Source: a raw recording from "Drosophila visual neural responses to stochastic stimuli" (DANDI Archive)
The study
The authors image neurons of the motion-detection circuit in the optic lobe of living fruit flies during visual stimulation. They alter ion channel expression in single cell types to ask how the timing of excitatory and inhibitory inputs affects the speed tuning of motion detection. Mi1 is an excitatory medulla input to T4, the direction-selective cell type for moving light edges.

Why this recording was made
It is one of many and serves as a control, from a female fly with no channel manipulation listed; other flies carry NaChBac or extra slowpoke in Mi1. Mi1 axons express GCaMP6f (brighter when calcium rises), imaged by two-photon at 930 nm. There is one greyscale fluorescence panel. The clip is a 59.69 s excerpt (195 frames, about 0.31 s apart, each averaging 4 raw frames at a stated 13 Hz) from within a longer recording, so fast changes are blurred. Contrast is fixed; light smoothing; enlarged 2x. Frames appear already motion-corrected, so jumps or black margins may be artefacts; bleaching is uncorrected. Stripes or uniform flicker are probably stray stimulus light. Scale, orientation and the stimulus during this clip are not recorded; it may be uneventful.

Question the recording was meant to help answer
How does calcium in Mi1 axons change over time during visual stimulation in unmanipulated flies, for comparison with flies with altered channels?

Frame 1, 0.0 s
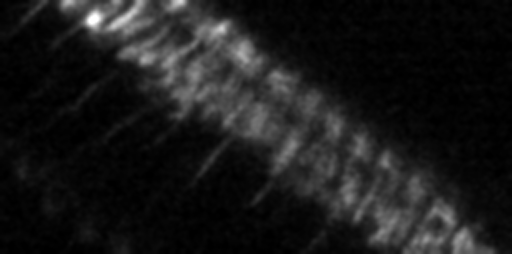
Mi1 is a columnar neuron, one per medulla column, so this band is an array of neighbouring Mi1 cells, each sampling an adjacent point of visual space. From other work, light inhibits L1, whose glutamate otherwise inhibits Mi1, and a parallel GABA-dependent route contributes too (PMC6845231). A brightness increase therefore relieves Mi1, which depolarises, largely in a graded way, admits calcium through voltage-gated channels and releases acetylcholine onto T4 dendrites in layer M10. T4 compares this excitation with differently timed inhibition from neighbouring columns, so Mi1's kinetics help set which speeds it prefers. NaChBac or extra slowpoke should alter those kinetics; this fly shows how unmodified axons behave.

The band is probably the axon terminal layer, M9/M10. Thin, faint neurites run into it from one side only, as expected of axons descending from more distal layers, while the opposite side is dark. Within it, terminals form brighter clumps and strands repeating along the layer, consistent with columns.

GCaMP6f is dimly to moderately bright in most terminals and brightest at one end of the band. One frame cannot tell resting calcium from a response, and that gradient could equally reflect expression, arbor density or focal depth. It provides the starting level against which later changes can be judged.

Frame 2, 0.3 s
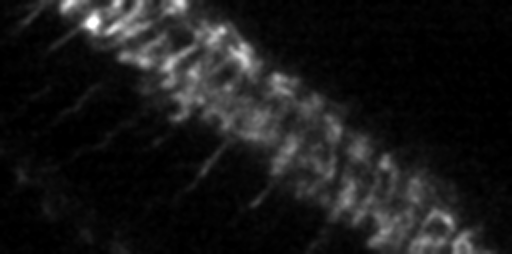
The Mi1 terminals show no clear calcium response over this interval. The array stays about as bright overall, with no shared rise and no neighbouring columns lighting up in sequence. Mi1 and GCaMP6f are fast enough that a strong response to brightening should show within one of these 0.3 s frames, so most of these axons probably received little net drive, or a brief or weak response was averaged away.

What differs is which parts of the arbors are in view. Toward the brighter end, varicosities and strands look crisper and dark gaps open between them, while segments of the thin descending axons fade or appear. Calcium entry should brighten a terminal without redrawing its outline, so the brain probably shifted slightly in depth, as it can in a living fly. The few brighter strands at the band's inner edge, away from the incoming axons, could include local calcium rises, but this pair cannot separate those from refocusing.

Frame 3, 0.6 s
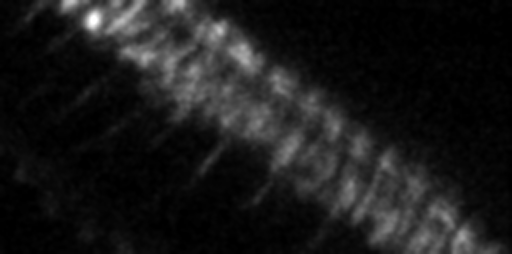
The Mi1 terminals still show no shared calcium change. Around the strands that stood out a moment ago, the arbor loses sharp peaks while the dark gaps between branches partly fill in. Calcium leaving a terminal would dim it in place and leave the gaps dark, so this softening more likely reflects the tissue moving in depth or during the averaged scans. The incoming axons blur too, and toward the dimmer end a straight oblique strand becomes visible while a ring-like arbor changes outline, which also fits a different slice of the same cells.

The inner-edge strands suspected of local calcium rises soften along with their neighbours, which favours refocusing, although a small GCaMP6f signal could also have decayed in this time. Clumps along that edge remain roughly regularly spaced, probably reflecting the column repeat. With no sequence or synchrony across columns, there is no sign of a strong visual drive yet.

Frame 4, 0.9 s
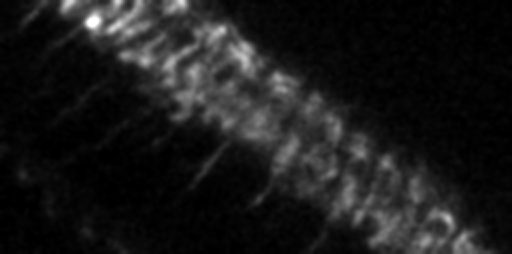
Mi1 calcium now begins a small shared rise in the middle of the layer. Terminals there brighten together by about 4% in one frame, several times their usual frame-to-frame variation, while the two ends of the array do not clearly join in. This is probably the start of a response, though one step cannot show whether it will last.

The terminals also recover crisp strands while the gaps between them darken, and the descending axons sharpen in step. A calcium rise would brighten the branches but would not also empty the spaces around them, so the tissue has returned to focus at the same moment. Refocusing alone is unlikely to explain the mean brightening, because a similar sharpening at 0.3 s changed the mean by less than 1%. The softening at 0.6 s therefore looks like reversible brain movement, perhaps from muscle activity or hemolymph pumping, laid over a separate calcium change.

The clearer view shows Mi1 terminals as branching, varicose neurites curving around unlabelled spaces. Those spaces probably hold other neurites of the layer, including T4 dendrites and other columnar inputs, so Mi1 release sites would lie close to their targets.

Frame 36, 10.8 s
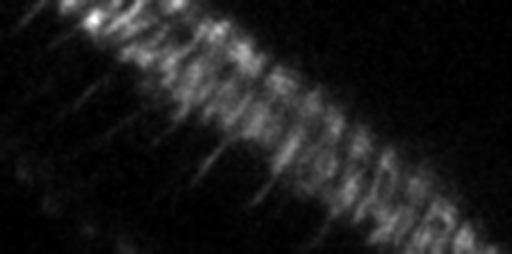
Mi1 terminals have passed through a full calcium response and are entering another. In the middle of the layer GCaMP6f climbed by about 12% within 2.5 s, peaked near 17% at about 5 s, then lost half of that in roughly 0.6 s and was back at its starting level by about 6.5 s. It stayed flat for four seconds and is rising again at 10.8 s. Columns rose together within one frame, so any sequence is faster than about 0.3 s.

The middle columns changed most and the ends least, and bright clumps gained more than dark tissue beside the layer, which barely changed. Stray stimulus light would add evenly, so calcium is the better explanation. Shared timing points to a stimulus covering many columns, probably with stronger drive to some of them, although a brain-wide state change could also act on all at once.

Sharp and soft views have kept alternating at an apparent 1.3 Hz throughout, during both the response and the flat period, so the brain movement is recurrent and separate from it. Rhythmic muscle activity or hemolymph pumping could cause it, and its true rate may be faster than these frames can resolve.

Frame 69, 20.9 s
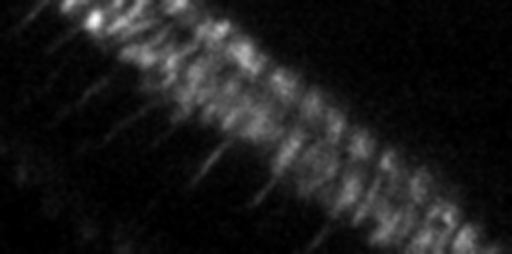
Mi1 terminals have responded a second time and now begin a third rise. The middle of the layer reached about 18% above its starting level by 11.4 s, held roughly 12 to 16% until about 14.5 s, and was back down by 16 s. It then drifted slightly lower before brightening abruptly at 20.6 to 20.9 s. The rises have begun at about 1.0, 10.9 and 20.7 s. Such regular ten-second spacing, with roughly half of each cycle raised, suggests alternating stimulus and rest epochs rather than spontaneous activity, though the stimulus is unknown.

The response outlasts a single transient. In other recordings Mi1 calcium peaks at light onset and relaxes to a plateau within about 2 s of a 5 s flash (PMC6845231), so sustained drive of this kind could hold it up, as could repeated brief responses blurred together.

This plane shows many arbors as two clumps, one near the axon-entry side and one at the inner edge, with dimmer neurite between. These may be the M9 and M10 parts of each terminal; if so, the inner tier is the likelier site of contact with T4 dendrites. Both tiers brighten by similar fractions, as expected if calcium rises through the whole terminal.

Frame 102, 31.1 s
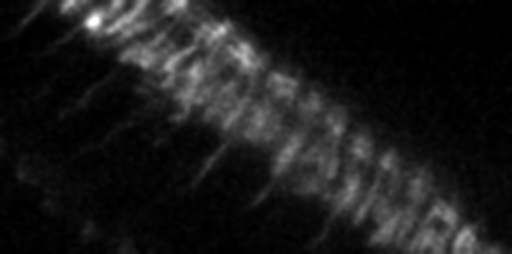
Mi1 terminals have completed a third, weaker response and are starting a fourth. The middle of the layer reached about 12% above its starting level near 22.8 s, sagged to half that, rose again to about 13% at 24.6 s, and fell close to its resting level within about a second. It then stayed flat until a new rise just before 31.1 s. The earlier responses had differently timed peaks, so the drive within each epoch probably varies, as a changing scene would produce. Identical repeated flashes should give more similar shapes.

The brightest clump, where a descending axon meets the entry side of the layer, does not follow this cycle clearly. It has stayed the brightest whether its neighbours were raised or at rest, which favours dense GCaMP6f-filled membrane over a strong response. Its column may also lie outside the effective stimulus.

A hooked neurite and a dark unlabelled space near the brighter end sharpen and soften with the recurrent movement but stay in place. An oblique strand runs from an entry-side clump toward the inner edge. This modestly supports the idea that the two tiers belong to the same terminals, but overlapping neighbouring columns could look similar.

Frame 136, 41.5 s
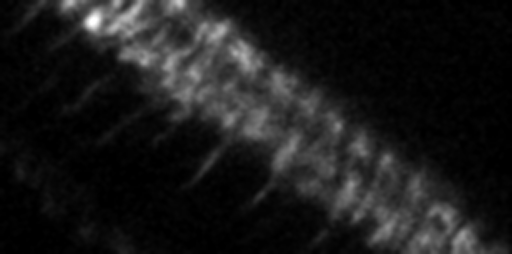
Mi1 terminals have given a fourth, strong response and are a second into a fifth. Calcium in the middle of the layer rose over about a second to 16 to 18% above its resting level at 32.0 to 33.5 s, lost half of that in about 0.9 s and reached rest by about 36 s. This response spread farther than the weaker one before it, with smaller rises toward both ends, so more columns were probably driven. After four flat seconds, a sharp rise of about 11% appeared within a single frame at 40.6 s and had already half decayed by 41.5 s.

The contrast between a one-second climb and a one-frame jump suggests that Mi1 is following differences in the stimulus. Neither gives Mi1's own rise time without knowing when the light changed, and 0.3 s averaging blurs the fastest part.

The hooked neurite, the oblique strand and the brightest entry-side clump all remain in place. The strand still dims and brightens within a fraction of a second, but the spaces beside it fill when it dims and empty when it brightens, as refocusing would produce. That fast flicker is movement, while the shared changes lasting seconds are calcium.

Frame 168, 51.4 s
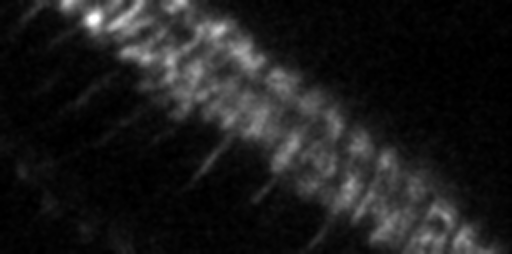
Mi1 terminals have finished their fifth response and entered a sixth. Calcium in the middle of the layer climbed again to about 15% at 42.8 to 43.4 s, dipped, recovered to about 10% at 45.2 s and then fell slowly, reaching rest only by about 50 s. The longer tail could reflect weaker drive continuing or slower calcium clearance after repeated input. A sixth rise, to about 12%, is under way at 51.4 s, close to ten seconds after the last one began. Regular onset with irregular shape again suits a timed but varying stimulus.

The brighter end behaved differently. Its terminals and the brightest entry-side clump rose gradually to a broad maximum around 46 to 47 s and declined again, without falling between responses. That slow hump does not match the cycle, so gradual focus drift at this edge is likelier than visual drive, although slow calcium change cannot be excluded.

Toward the dimmer end, a descending axon and a straight oblique strand stand out at 51.4 s, but they come and go with the recurrent movement and with rising calcium. Dark clefts separate several arbors there. Mi1 arbors are known to be unicolumnar (PMC5435463), so these clefts probably mark column borders filled by unlabelled neurites or glia.

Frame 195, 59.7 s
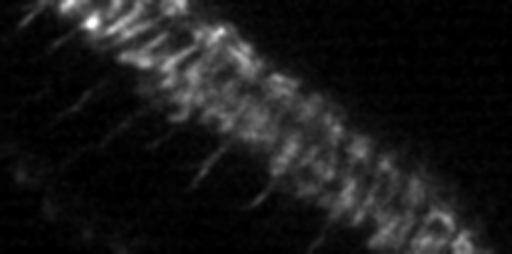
Mi1 terminals end the clip at rest after a sixth response. Calcium in the middle of the layer peaked at about 19% above its starting level at 51.7 to 52.0 s, the largest rise of the minute, fell almost to rest by 53.5 s, and rose again to about 12% at 54.8 s. It then declined gradually, losing half of that in about 2 s, and finishes about 3% below the starting level. Two separate peaks in one raised epoch suggest that Mi1 can follow changes in its drive over one to three seconds. The small final deficit could be bleaching, calcium loss or focus.

The arbors soften and sharpen within about a second all the while. The hooked neurite and oblique strand return in place, with thin parallel strands beside them running across the layer, probably neurites passing between the two tiers.

This minute therefore contains six modest responses in unmodified Mi1 axons, beginning about every ten seconds and shared by the middle columns. Each calcium rise should increase acetylcholine release onto T4, although this movie does not report release. Response kinetics in the strict sense would still require the stimulus timing and signals from individual columns.

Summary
Mi1 neurons, one per medulla column, carry brightness-increase signals to T4. From other work, light silences L1's inhibitory glutamate release, with a GABA-dependent route acting in parallel (PMC6845231), so Mi1 depolarises, its axonal calcium rises and it releases acetylcholine onto T4 dendrites.

Here, GCaMP6f fills descending axons and a band of varicose terminals, probably M9/M10. Terminals in the middle of the layer give six shared calcium rises, beginning at about 1, 11, 21, 31, 40.5 and 51 s. Each peaks 12 to 19% above rest, stays raised for roughly 3 to 6 s with a shape that differs between cycles, and is followed by a flat or slowly falling period. Columns rise together within one 0.3 s frame, and the ends of the band respond weakly. The resting level returns to within about 5% each time, so bleaching is slight.

Recurrent brain movement, at an apparent 1.3 Hz, softens and sharpens the arbors throughout, but it is almost unrelated to the slow rises, which have similar size in sharp and in soft views. The arbors keep the same layout for the whole minute. A slow brightening near the brighter end around 46 s, also visible in the kymograph, does not follow the ten-second cycle and is probably focus drift.

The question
Partly. Unmanipulated Mi1 axons show modest, repeated calcium rises at regular ten-second spacing, probably alternating stimulus and rest epochs. Stray light is unlikely to be the cause, because dark tissue barely brightens and the rises differ between terminals. The same ten-second cycle appears in clips from one NaChBac fly and two slowpoke flies, which favours a shared protocol. Two other control clips are too noisy to show it clearly.

Signal rose about threefold in that NaChBac fly and about 2.5-fold or more in the slowpoke flies, but the clips differ in plane, baseline and perhaps stimulus, so this is not a measured channel effect. The clip gives response size and approximate time course only. Some falls took 0.3 to 1.2 s to half and others about 2 s, which includes stimulus changes, GCaMP6f decay and frame averaging. Stimulus-aligned signals from individual columns in several flies are needed.

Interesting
1. The middle columns respond together, by up to about 17% on average at the most responsive spots, while terminals near both ends change little. The stimulus may drive only part of visual space, or baseline fluorescence and focus may differ along the layer. Moderate confidence. Mapping each column's receptive field would separate these.

2. Epochs share their onset spacing but not their shape, with one broad rise at 31 s and two peaks after 51 s. Mi1 is probably following a varying stimulus. Moderate confidence. Replaying an identical sequence would show whether the shape repeats.

3. Many arbors carry an entry-side and an inner-edge clump, and both brighten by similar fractions. These may be the M9 and M10 tiers of one terminal, sharing one calcium signal but with different synaptic partners. Moderate confidence, since neighbouring columns could overlap. Sparse labelling of single Mi1 cells with presynaptic and layer markers would test this.

